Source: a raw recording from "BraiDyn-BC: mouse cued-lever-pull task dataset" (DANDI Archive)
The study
Water-restricted, head-fixed mice were trained over 15 sessions to pull a lever with the right forelimb within 1 s of a tone and hold it for a water drop, while the dorsal cortex was imaged.

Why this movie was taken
It is one of many recordings linking cortex-wide activity to movement and learning; this excerpt was not chosen for its content. Awake female VGluT1-Cre::Ai162 mouse VG1-GC#119, 175 days old, training day 15. GCaMP6s in excitatory neurons reports population calcium, not single cells, through the intact skull. Left: blue-excited fluorescence, fixed contrast. Right: blue minus violet dF/F against each pixel's 25th percentile in this clip, -7.7% (black) to +21.4% (white); some blood-flow signal remains on vessels. Olfactory bulbs top, visual cortex bottom, left hemisphere left. 199 frames, 0-59.4 s, about 0.3 s each (9 raw frames averaged, blurring faster events); motion-corrected by the authors, no bleaching correction; spatial scale not recorded. Tones (0.2 s) at 3.8, 32.1, 46.7 s, each followed by a successful pull; water at 4.5, 32.9, 46.9 s. Main pulls 4.5-7.4, 8.1-9.5, 14.5-15.5, 32.8-35.4, 37.2-38.7, 46.7-49.4 s; others, many without a tone, fall between. Licking accompanies most pulls.

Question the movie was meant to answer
How does activity across the dorsal cortex relate over time to tones, lever pulls, licking, water and body movement?

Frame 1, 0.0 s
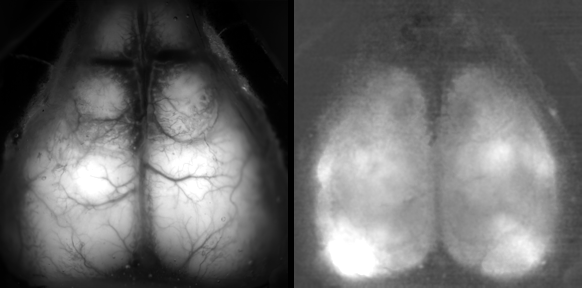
The dorsal cortex of this awake mouse is a bilateral sheet of interconnected areas: secondary and primary motor cortex toward the front, somatosensory cortex behind and to the side, retrosplenial cortex along the midline, visual cortex at the back. When excitatory neurons fire, calcium enters and GCaMP6s brightens, so each patch reports the summed activity of many cell bodies and their processes, including axons arriving from elsewhere; its slow decay outlasts the spikes. Vessels appear dark in raw fluorescence because haemoglobin absorbs light. In a trained animal, a tone must be turned into a right-forelimb pull, which in rodents depends on mainly left motor cortex, with touch, proprioception, licking and reward feeding back. The experiment asks how these steps spread across the cortex.

Now, 3.8 s before the first tone and with no pull or lick recorded, the cortex is already active but uneven. Left posterior-lateral visual cortex is strongest, saturating; on the right, visual cortex and a focus in probable forelimb cortex are about equally strong, near 17-18%, while medial frontal and retrosplenial territory is weaker. This is ongoing activity, perhaps from vision, arousal or small body movements; one frame cannot say which. The left-right visual difference could reflect unequal input to the eyes or spontaneous fluctuation. Uncorrected bleaching may slightly raise early values.

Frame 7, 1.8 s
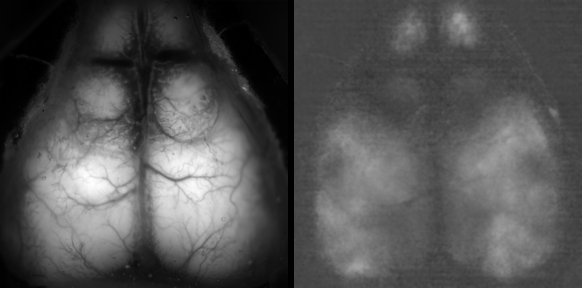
The excitatory network is coming down from its earlier burst, two seconds before any tone. Left somatosensory cortex rises briefly at 0.3 s, then activity drains from both hemispheres together. Frontal motor areas fade first, largely by 0.9 s, while somatosensory and posterior-lateral visual cortex fade more slowly, leaving a small focus in left visual cortex. Because GCaMP6s decays over roughly a second, firing probably dropped earlier than the signal suggests. Bleaching is far too slow to explain the fall; residual blood-flow signal could contribute. The matched timing on the two sides suggests a shared influence, such as waning arousal or the end of a small movement, perhaps coordinated through callosal and thalamic connections.

The olfactory bulbs do the opposite: both brighten from 0.3 s, stay strong through 1.5 s and begin to weaken by 1.8 s. Mitral and tufted cells, the bulb's output neurons, are the likely source, perhaps driven by a sniffing bout or an odour, though breathing is not shown here.

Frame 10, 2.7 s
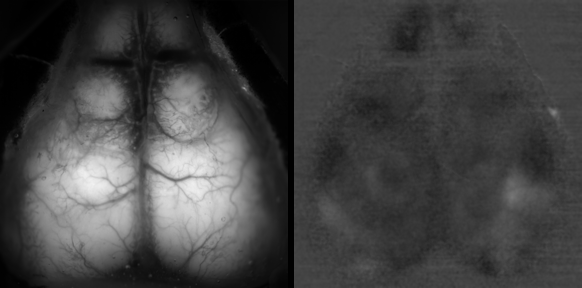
The excitatory network completes its descent into a quiet state about a second before the tone, while the animal is nearly still. Somatosensory and visual cortex dim together on both sides through 2.4 s, and by 2.7 s most of the dorsal cortex is below its 25th-percentile baseline, lowest in lateral somatosensory cortex and small frontal patches. The load sensor averages only 0.3 of its session mean in the 2 s bin containing this moment, against 0.9 in the bin before, so withdrawn movement feedback and arousal drive are the likeliest causes, with local inhibition limiting recurrent firing. A delayed rise in blood volume, incompletely corrected, could deepen the drop.

The quieting is not uniform. A focus in right posterior-lateral cortex, probably posterior barrel or adjoining higher visual cortex, outlasts the right visual patch behind it, while the left keeps only a faint lateral band. Local sensory input, perhaps from the whiskers, could sustain it, but none is recorded.

The olfactory bulbs now fall too, the left ahead of the right, to below baseline. Their bout was therefore brief, consistent with a passing odour or sniffing episode.

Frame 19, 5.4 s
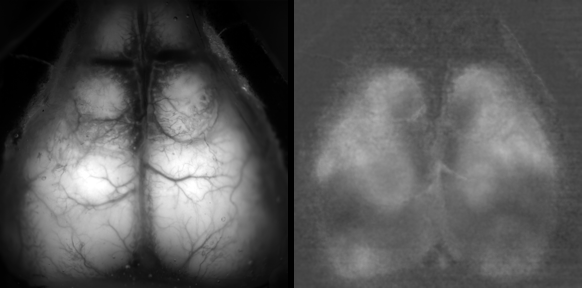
The cortex passes from quiet, through a transient reorganisation, into a broad movement-and-reward state. By 3.3 s, half a second before the tone, anterolateral motor, retrosplenial and right visual cortex are raised while limb somatosensory cortex stays low, and the pattern holds through 3.6 s. The tone therefore cannot have caused it; anticipation or spontaneous activity could. By 3.9 s, as the tone sounds, the rise has collapsed, and by 4.2 s somatosensory and visual cortex are deeply below baseline, so 2.7 s was not the end of the descent. The load sensor averages 0.3 of its session mean over 2-4 s, so low movement and low sensory drive go together here.

After pull onset and water, frontal motor, visual and retrosplenial areas recover by 4.8 s. Motor and lateral somatosensory cortex then strengthen, and the core of the limb areas fills in last, by 5.4 s. This order fits motor output followed by touch and proprioceptive feedback. Its bilateral spread suggests licking, posture and arousal add to the right-forelimb command; load-sensor movement rises to 1.5. The olfactory bulbs also recover from their trough.

The midline sinus and its veins flare at 4.5 s, within one frame of pull onset, and a spot outside the cortex dims with them. That speed points to a movement-locked optical or vascular effect rather than neuronal firing.

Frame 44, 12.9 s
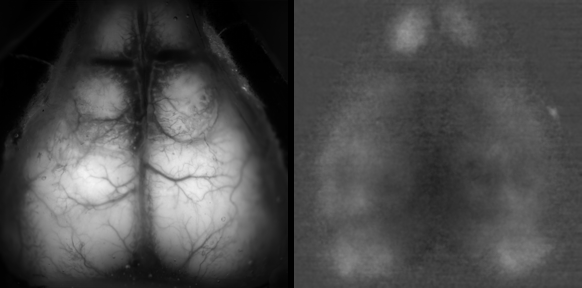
Pulling and licking hold sensorimotor cortex in a sustained bilateral active state through three pulls, and then it lets go. Limb somatosensory cortex stays raised on both sides from 6.6 to 9.0 s, with a focus in the right hemisphere, opposite the left limb. This probably reflects left-paw bracing or other bilateral body movement in addition to the right-forelimb pull. Visual cortex meanwhile drops well below baseline by 9.0 s, then recovers, right side first, from about 11.1 s. Limb cortex strengthens again at the same time, during a brief untoned pull at 11.0-11.3 s with licking. By 12.9 s, with no pull or lick and body movement averaging only 0.3 of the session mean, limb cortex has returned to baseline and medial cortex is below it. Lateral visual areas remain active, so the network has redistributed rather than simply fallen silent.

The olfactory bulbs peak near 7.8, 10.2 and 12.6 s, in the gap after each pull, and are weaker while the lever is pulled. Sniffing that resumes when licking stops could explain this, but breathing is not recorded. The spot outside the cortex dims with each pull and returns between pulls, so it marks movement rather than bulb activity. The midline sinus flares with all three pulls, again pointing to a movement-linked vascular or optical effect.

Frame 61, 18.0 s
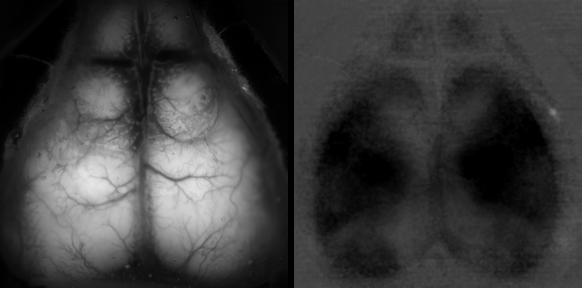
Sensorimotor cortex runs through another activation, this time around a pull with no tone, so a sound is not needed to recruit it. By 13.8 s, before the pull at 14.5 s, visual and lateral somatosensory cortex, probably whisker areas, are active on both sides, more on the right, while limb cortex is at or below baseline. Whisking, arousal or small preparatory movements could drive this, although the load sensor registers little body movement then. Limb areas rise within about 0.3 s of pull onset, reaching about 9% in right forelimb cortex at 14.7 s, and dominate by 15.6 s with a sharp right-hemisphere focus. A rise that follows onset fits touch and proprioceptive feedback, although GCaMP6s also delays it.

Limb activity outlasts the pull at 16.2 s, then collapses as load-sensor movement falls to 0.4 of the session mean. Visual cortex rebounds briefly at 17.1 s, and by 18.0 s limb and lateral somatosensory cortex are deeply below baseline, while medial areas are less affected, resembling 4.2 s. Reduced input and local inhibition probably contribute, perhaps exaggerated by delayed, undercorrected blood-volume change.

The olfactory bulbs are lowest just before the pull, climb during it, peak at about 16.5 s and fall again, so their rise trails the cortical one by roughly a second.

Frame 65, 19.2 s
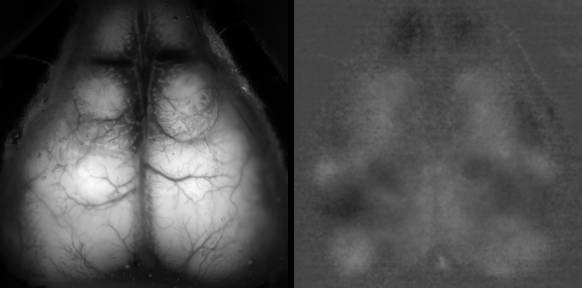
The cortex leaves its post-pull trough in sequence, medial areas first and lateral areas after, around an untoned pull with licking at 18.7-19.3 s. Medial frontal cortex, probably secondary motor, rises at 18.3 s, about 0.4 s before the lever moves and slightly stronger on the left. By 18.6 s retrosplenial cortex has joined it, while limb and lateral somatosensory cortex stay deeply suppressed. Those lateral areas recover abruptly at 18.9 s, just after pull onset. By 19.2 s the medial frontal activity has faded, and anterolateral motor, forelimb and posterior-lateral visual cortex lead on both sides, with part of limb and barrel cortex still lagging.

This order fits preparation of a self-chosen movement followed by motor output and paw feedback. In other mice, secondary motor cortex contributes more to internally driven than to externally driven locomotion (PMC10120783). An internally generated state change that makes the pull more likely is an alternative, because one pull cannot show cause. The lateral jump within about 0.3 s suggests resumed firing. The midline sinus is still dark at 18.3 s, so the first medial frontal rise is probably neuronal, but it brightens from 18.6 s and may inflate the retrosplenial signal.

The olfactory bulbs stay below baseline, not yet following this recovery.

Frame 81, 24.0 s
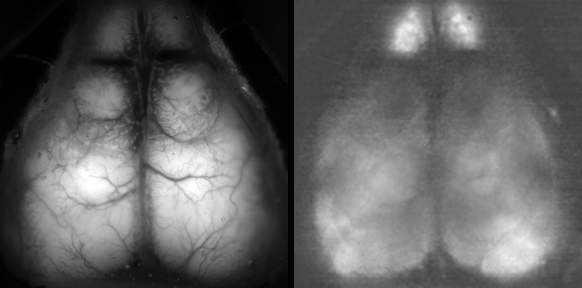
The cortex does not hold its recovery: with the pull over and body movement at half the session mean, it slides into another sensorimotor trough, then re-enters a broad active state with a new untoned pull. Limb somatosensory cortex is lowest at 20.7 s, deeper on the left, while right posterior-lateral cortex rises. By 21.6 s the trough has reached anterolateral motor cortex, leaving a lateral focus, probably barrel cortex, stronger on the right. Whisker input could sustain it.

At 21.9 s, as the lever is pulled (21.8-22.4 s, with licking), limb, lateral somatosensory and motor areas rebound on both sides, and all are strong by 22.5 s. Limb and posterior-lateral visual cortex keep climbing to 24.0 s, long after this pull, while anterolateral motor cortex slips from about 4.6 to 3%. The load sensor averages 1.5 of its session mean over 22-24 s, so other body movement, with sensory feedback and arousal, probably sustains the posterior emphasis more than a lever command does.

The olfactory bulbs rise from 19.5 s, after the previous pull, and are strong by 20.4 s as cortex quiets. They weaken to 22.2 s, especially the right, then climb alongside active limb and visual cortex. A lag behind cortex would produce both patterns; renewed sniffing is possible but unmeasured.

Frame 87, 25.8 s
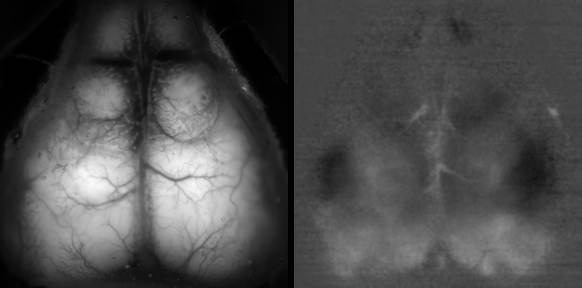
The excitatory network reaches the top of its posterior-led activation and then shuts down, but the shutdown starts locally. Right posterior-lateral visual cortex climbs to saturation at 24.6 s, and limb somatosensory cortex, especially on the left, stays strong to 24.9 s. A very brief pull at 24.2-24.3 s, without licking, falls near this peak, but the climb began well before it, and load-sensor movement stays high at 1.3 of the session mean, so general body movement and arousal explain the state better. Lateral somatosensory cortex, probably barrel or face, is already sinking at 24.9 s, right side first, and is below baseline by 25.5-25.8 s on both sides. A purely global loss of arousal would not readily give this order. Reduced whisker or facial input, with local inhibition, is a plausible alternative, though neither is measured.

From 25.2 s the decline becomes general. Frontal motor cortex dips, more on the right, limb cortex fades and the visual asymmetry dissolves, leaving both visual areas modestly active at 25.8 s. The earlier 20.7 s trough was deepest in limb cortex, so troughs differ in pattern.

The olfactory bulbs peak at 24.6 s, at about 16% their strongest yet, hold until 24.9 s, then fall with the cortex, the right below baseline. The midline sinus flares at 24.3 s, with the brief pull, then fades slowly, so vascular or motion effects may contribute nearby.

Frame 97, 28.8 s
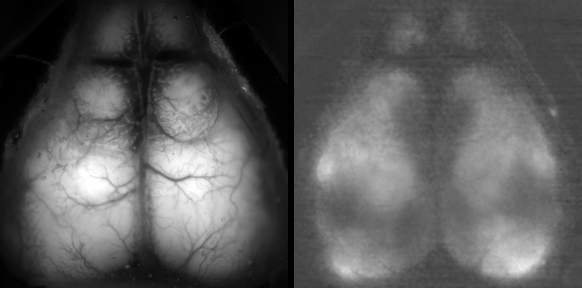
The excitatory network falls into one of its deepest troughs while body movement is low, then rebounds within about half a second as the animal makes an untoned pull with licking (27.8-28.4 s). At 26.4 s, probable barrel or face cortex partly recovers while limb somatosensory cortex dips, so suppression first shifts between areas. By 27.3 s it has merged across both somatosensory cortices and reached lateral visual cortex, while medial frontal and retrosplenial areas are spared. Load-sensor movement averages 0.5 of the session mean here, so lost sensory drive plus local inhibition could explain it, perhaps deepened by undercorrected blood volume.

Retrosplenial cortex rises in the frame that contains pull onset, but the midline sinus flares with it, so this lead cannot be trusted. By 27.9 s visual, frontal and limb areas have risen sharply, pointing to synchronous renewed firing. Limb cortex strengthens by 28.2 s, and at 28.8 s anterolateral motor cortex and small lateral foci, probably mouth or face cortex, are strongest while medial cortex fades. Licking (27.9-28.6 s) is a likely driver of those lateral foci, and their shared order with 18.3-19.2 s links the sequence to pulling. Barrel territory lags.

The olfactory bulbs stay profoundly low until 27.9 s and rise above baseline by 28.8 s, trailing the cortex.

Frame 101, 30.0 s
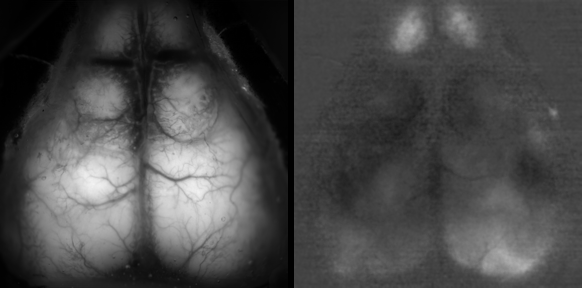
The sensorimotor network holds its activation only until about 29.1 s, roughly half a second after licking ends, then shuts down unevenly. The lateral foci, probably mouth or face cortex, and anterolateral motor cortex fade by 29.4 s. The fall steepens by 29.7 s, and by 30.0 s left motor and lateral somatosensory cortex are below baseline, with left limb cortex surviving as a faint island. Because GCaMP6s decays slowly, firing probably dropped before the steep fall, close to the end of the pull and licks. Barrel territory joined only modestly and sinks again, especially on the right, so mouth rather than whisker input probably drove the lateral foci.

The right hemisphere keeps more posterior activity: its visual cortex stays strong, with a weaker focus just in front, probably posterior parietal or higher visual cortex, while left visual cortex fades. Unequal visual input or locally sustained firing could explain this better than arousal alone.

The olfactory bulbs climb together to a peak around 29.4-29.7 s as cortex collapses, and remain strong. Because their rise follows the cortical one by under a second, this looks like a delayed partner of the same bout, perhaps sniffing after licking, rather than output unrelated to cortex.

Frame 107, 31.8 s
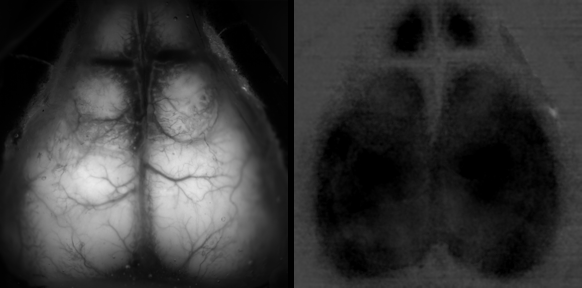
The excitatory network sinks into the broadest trough so far, deepening until just before the second tone, while the animal is nearly still. Right visual cortex loses its strong activity by 30.6 s. Limb somatosensory cortex then falls on both sides, deeply suppressed by 31.2 s. Small lateral foci, probably barrel cortex, rise on the left at 30.6 s and on both sides at 30.9 s, then vanish, so a brief whisker input is possible. Left visual cortex holds a weak focus until 31.2 s, and retrosplenial cortex lifts slightly at 31.5 s before both areas sink.

By 31.8 s even visual cortex is well below baseline, with frontal motor cortex less affected and limb cortex at the floor of the display, so its true depth is hidden. Tissue around the brain stays steady, arguing against a lamp dimming. Load-sensor movement averages only 0.3 of the session mean over 30-32 s, the same low value as before the first tone, so both tones met a still animal and a quiet cortex. Withdrawn movement feedback, thalamic or arousal drive is likely, perhaps deepened by undercorrected blood volume. Quiet troughs without tones mean the tone is not required.

The olfactory bulbs fall from peak to deep trough within about 2 s, ending another brief bout.

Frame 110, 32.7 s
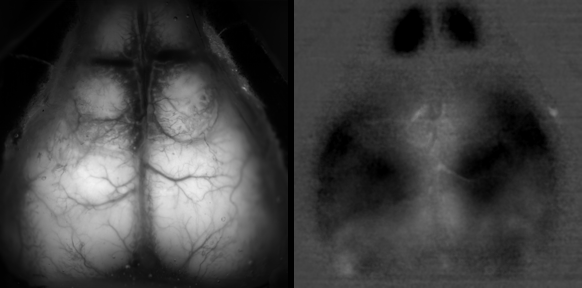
The excitatory network leaves its trough along the midline first, between the tone and the pull. The trough was not complete at 31.8 s: at 32.1 s, around the tone, lateral visual and left somatosensory cortex sink further. By 32.4 s medial frontal cortex, probably secondary motor, and retrosplenial cortex climb back toward baseline on both sides and visual cortex begins to recover, while limb somatosensory cortex stays deeply suppressed. This fits tone-triggered arousal or movement preparation before paw feedback arrives. A similar medial-first recovery at 18.3 s had no tone but did precede a pull by about 0.4 s, which favours movement preparation over a response to sound. The first tone was instead followed by collapse, so one trial cannot establish cause.

By 32.7 s, around pull onset, the medial and visual rise strengthens, with a small left posterior-lateral visual focus. Left somatosensory cortex recovers further than right, perhaps reflecting the right forelimb's early command or feedback. Midline veins flare too, so vascular or motion effects may inflate the nearby medial signal at this moment, though they were dark at 32.4 s.

The olfactory bulbs stay deeply low, not yet following this recovery.

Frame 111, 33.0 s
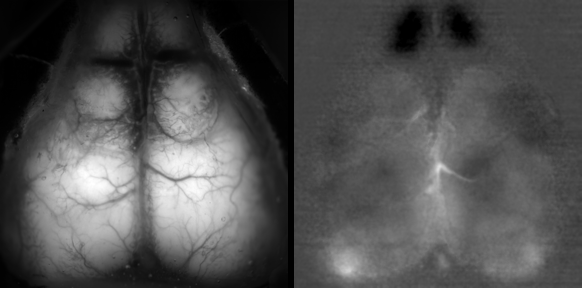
The excitatory network is now recovering across almost the whole dorsal cortex as the pull begins and water arrives. Posterior-lateral visual cortex leads, with a strong focus on the left and a weaker one on the right. Frontal motor cortex rises modestly on both sides, and limb and lateral somatosensory cortex climb from deep suppression almost to baseline. They remain the laggards, lowest in right limb and anterolateral cortex, which fits the right forelimb engaging the left hemisphere first, though one trial cannot show that.

The first rewarded pull followed the same order, with frontal, visual and retrosplenial areas ahead of limb cortex, so the sequence recurs with the task. The visual rise probably reflects movement-related arousal or changed visual input. Pull and water are too close together here to separate reward from movement.

The midline sinus and a right tributary vein flare strongly, as at 4.5 s, so blood-volume change or brain movement probably inflates neighbouring retrosplenial signal. The olfactory bulbs remain suppressed.

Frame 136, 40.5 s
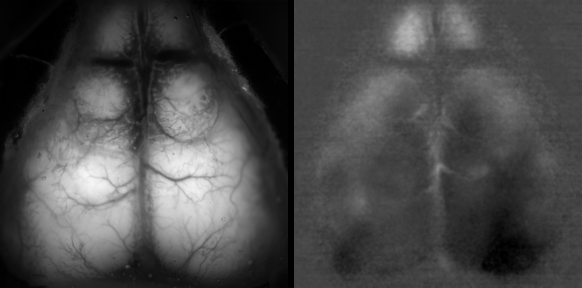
A run of pulls with licking and reward feedback drives sensorimotor cortex into a strong bilateral state, which is renewed by the second pull and then fades across the later ones. By 34.2 s limb somatosensory cortex has overtaken visual cortex, with frontal motor areas also raised, so limb cortex again follows the earlier frontal and visual rise. An untoned pull at 35.9-36.7 s lifts it again, to about 19% in a sharp right focus, probably forelimb cortex; left-paw bracing could explain that side. Yet limb cortex weakens through the pulls at 37.2-38.7 and 39.1-40.0 s, so its activity does not simply track the lever. Body movement falls in parallel, from 1.4 times the session mean at 34-36 s to 0.7 at 38-40 s, so weaker movement feedback is the simplest explanation; adaptation is also possible.

By 40.5 s visual cortex is deeply suppressed, especially on the right, while a bilateral anterolateral band, probably motor and mouth or face cortex, stays active. Licking, which continues almost without a break to 39.8 s and resumes at 40.5 s, probably sustains it.

The olfactory bulbs recover by 35.4 s, dip near 36.6 s and are bright during the pull at 38.1 s, so pulling does not silence them.

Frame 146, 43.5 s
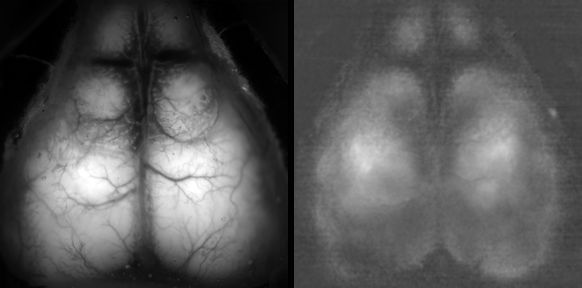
The excitatory network passes through a medial-first state into a strong limb-sensorimotor one around another untoned pull. The anterolateral motor and mouth or face band lasts to 41.4 s, shortly after a burst of licking ends, while visual cortex recovers patchily; the band is gone by 42.0 s as somatosensory cortex sinks. Retrosplenial and adjoining medial visual cortex rise instead on both sides, about 0.8 s before the lever moves. They stay raised at 42.6 s, when licking has begun and lateral somatosensory cortex is deeply suppressed.

The brief pull comes at 42.8-43.0 s. By 42.9 s frontal motor and limb areas rebound, barrel territory lagging. By 43.5 s limb cortex dominates both hemispheres and the medial rise has weakened. Paw feedback and postural adjustment after the pull could explain this strong, outlasting limb response. The midline veins are quiet at 42.0 s and flare at 42.6-42.9 s, with licking and pulling, so the medial rise is probably neuronal at first. That strengthens the case for a medial-to-lateral sequence that needs no tone but leads into movement.

The olfactory bulbs fade through 42.9 s, the right first, then partly recover as limb cortex peaks.

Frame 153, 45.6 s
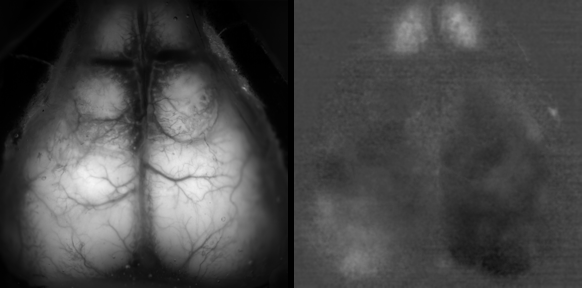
The limb-sensorimotor state holds for about a second beyond any recorded pull or lick, then shuts down in stages, ending in a quiet but lopsided cortex about a second before the third tone. Limb somatosensory cortex stays strong through 44.7 s as activity extends into posterior-lateral cortex, left first and then right, perhaps through whisker or visual input. The last pull and lick ended at 43.0 s, so lever feedback alone cannot sustain this; postural movement is plausible, since the load sensor still averages 0.8 of its session mean. By 45.0 s frontal motor and visual cortex have sunk on both sides and lateral barrel or face cortex has weakened, leaving limb cortex dominant. Slow GCaMP6s decay could prolong it; most of it is gone by 45.3 s.

The two visual cortices then part: the right plunges far below baseline while the left recovers to a weak focus by 45.6 s, when suppression also covers more of the right hemisphere. A purely global arousal loss would not readily produce this; unequal visual input or local inhibition is plausible, perhaps with uneven blood-volume correction.

The olfactory bulbs strengthen to 44.4 s, about a second behind limb cortex, dip at 45.0 s and brighten again as cortex quiets; this second rise has no cortical counterpart.

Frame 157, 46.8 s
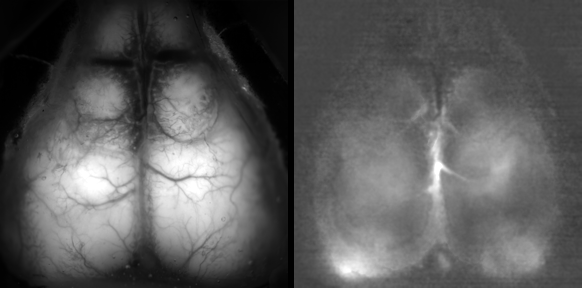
The excitatory network starts to reactivate before the third tone, then recruits sensorimotor cortex within about 0.3 s of the pull. Pull and tone are logged at the same 46.7 s, too close for the sound to have triggered the movement, so this pull was probably already under way as a self-timed act. At 45.9 s left visual cortex fades and right limb and posterior-lateral cortex stay suppressed. A small left visual focus returns by 46.2 s and is strong by 46.5 s, when left somatosensory cortex is also recovering ahead of the right. The tone cannot have started this; anticipation, preparatory movement or visual input could.

By 46.8 s limb and neighbouring somatosensory cortex are raised on both sides, with a focus in right somatosensory cortex, probably forelimb, and right visual cortex has recovered. Frontal motor cortex rises only modestly. Limb cortex reaches a high level sooner than in the earlier rewarded trials, perhaps because movement began before the lever registered it, but also because it starts near baseline here rather than from a deep trough. The midline sinus flares from 46.5 s, so a medial-first phase cannot be judged here.

The olfactory bulbs fade by 46.2 s, before the tone, ending another bout.

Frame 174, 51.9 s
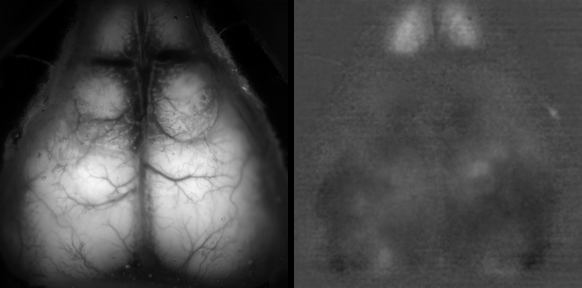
Pulling, licking and reward feedback again hold sensorimotor cortex in a strong bilateral state, through two pulls, which then collapses. At 47.7 s limb somatosensory, frontal motor and small lateral foci, probably mouth or face cortex, are raised together while visual cortex is still active. Visual cortex fades through 48.6 s, and both sides are below baseline by 49.2 s as limb cortex persists. This handover from visual to limb activity resembles the second rewarded trial.

A sharp right focus, probably forelimb cortex, persists through the first pull, again suggesting left-paw use. The lever is then pulled again without a tone at 49.9-50.8 s, with licking, and left limb cortex strengthens from 50.1 s; its peak lies farther anterolaterally, in probable forelimb cortex, at 50.7-51.0 s. The side opposite the pulling paw thus leads in this second pull. By 51.9 s, about a second after pulling and licking stop, only a weak right limb focus remains, with lateral somatosensory and posterior-lateral visual cortex slightly below baseline.

The olfactory bulbs brighten during the pulls, peak near 51.3 s and stay strong through the collapse, so their decline lags the cortical one.

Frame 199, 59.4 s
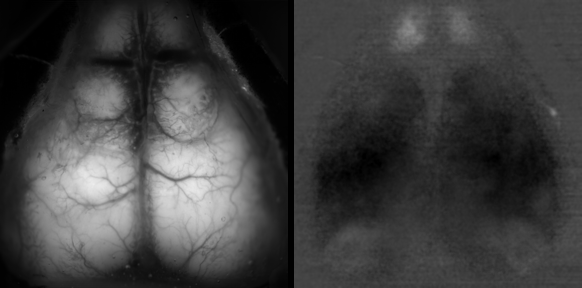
The excitatory network ends the recording by cycling through sensorimotor and medial-visual states around two untoned pulls with licking (53.1-54.3 and 57.1-57.6 s), then falls into another deep trough. At 52.8-53.1 s, as the first begins, probable barrel cortex is raised on both sides while anterolateral motor or mouth cortex is low, especially on the right. By 54.3 s limb somatosensory and frontal motor cortex dominate, and limb cortex peaks near 54.9 s, after the pull. By 55.8 s only weak limb islands remain and visual cortex is deeply low. Whisking before the pull, then paw feedback, could explain this order.

Medial frontal and retrosplenial cortex edge above baseline by 56.4-56.7 s, before the second pull, while face cortex is deeply low and the midline sinus still quiet. At 57.0 s they and visual cortex jump, although a strong venous flare then inflates the medial signal. By 58.2 s limb cortex is active, medial activity has faded and barrel territory lags, repeating the medial-to-lateral sequence. By 59.4 s, with no pull or lick for nearly 2 s, motor and somatosensory cortex are profoundly suppressed and visual cortex is near baseline. These cycles need no tone, but they do accompany movement.

The olfactory bulbs dip as each pull begins and peak afterwards, near 54.6-54.9 and 58.5 s, consistent with a delayed link to movement, perhaps through sniffing.

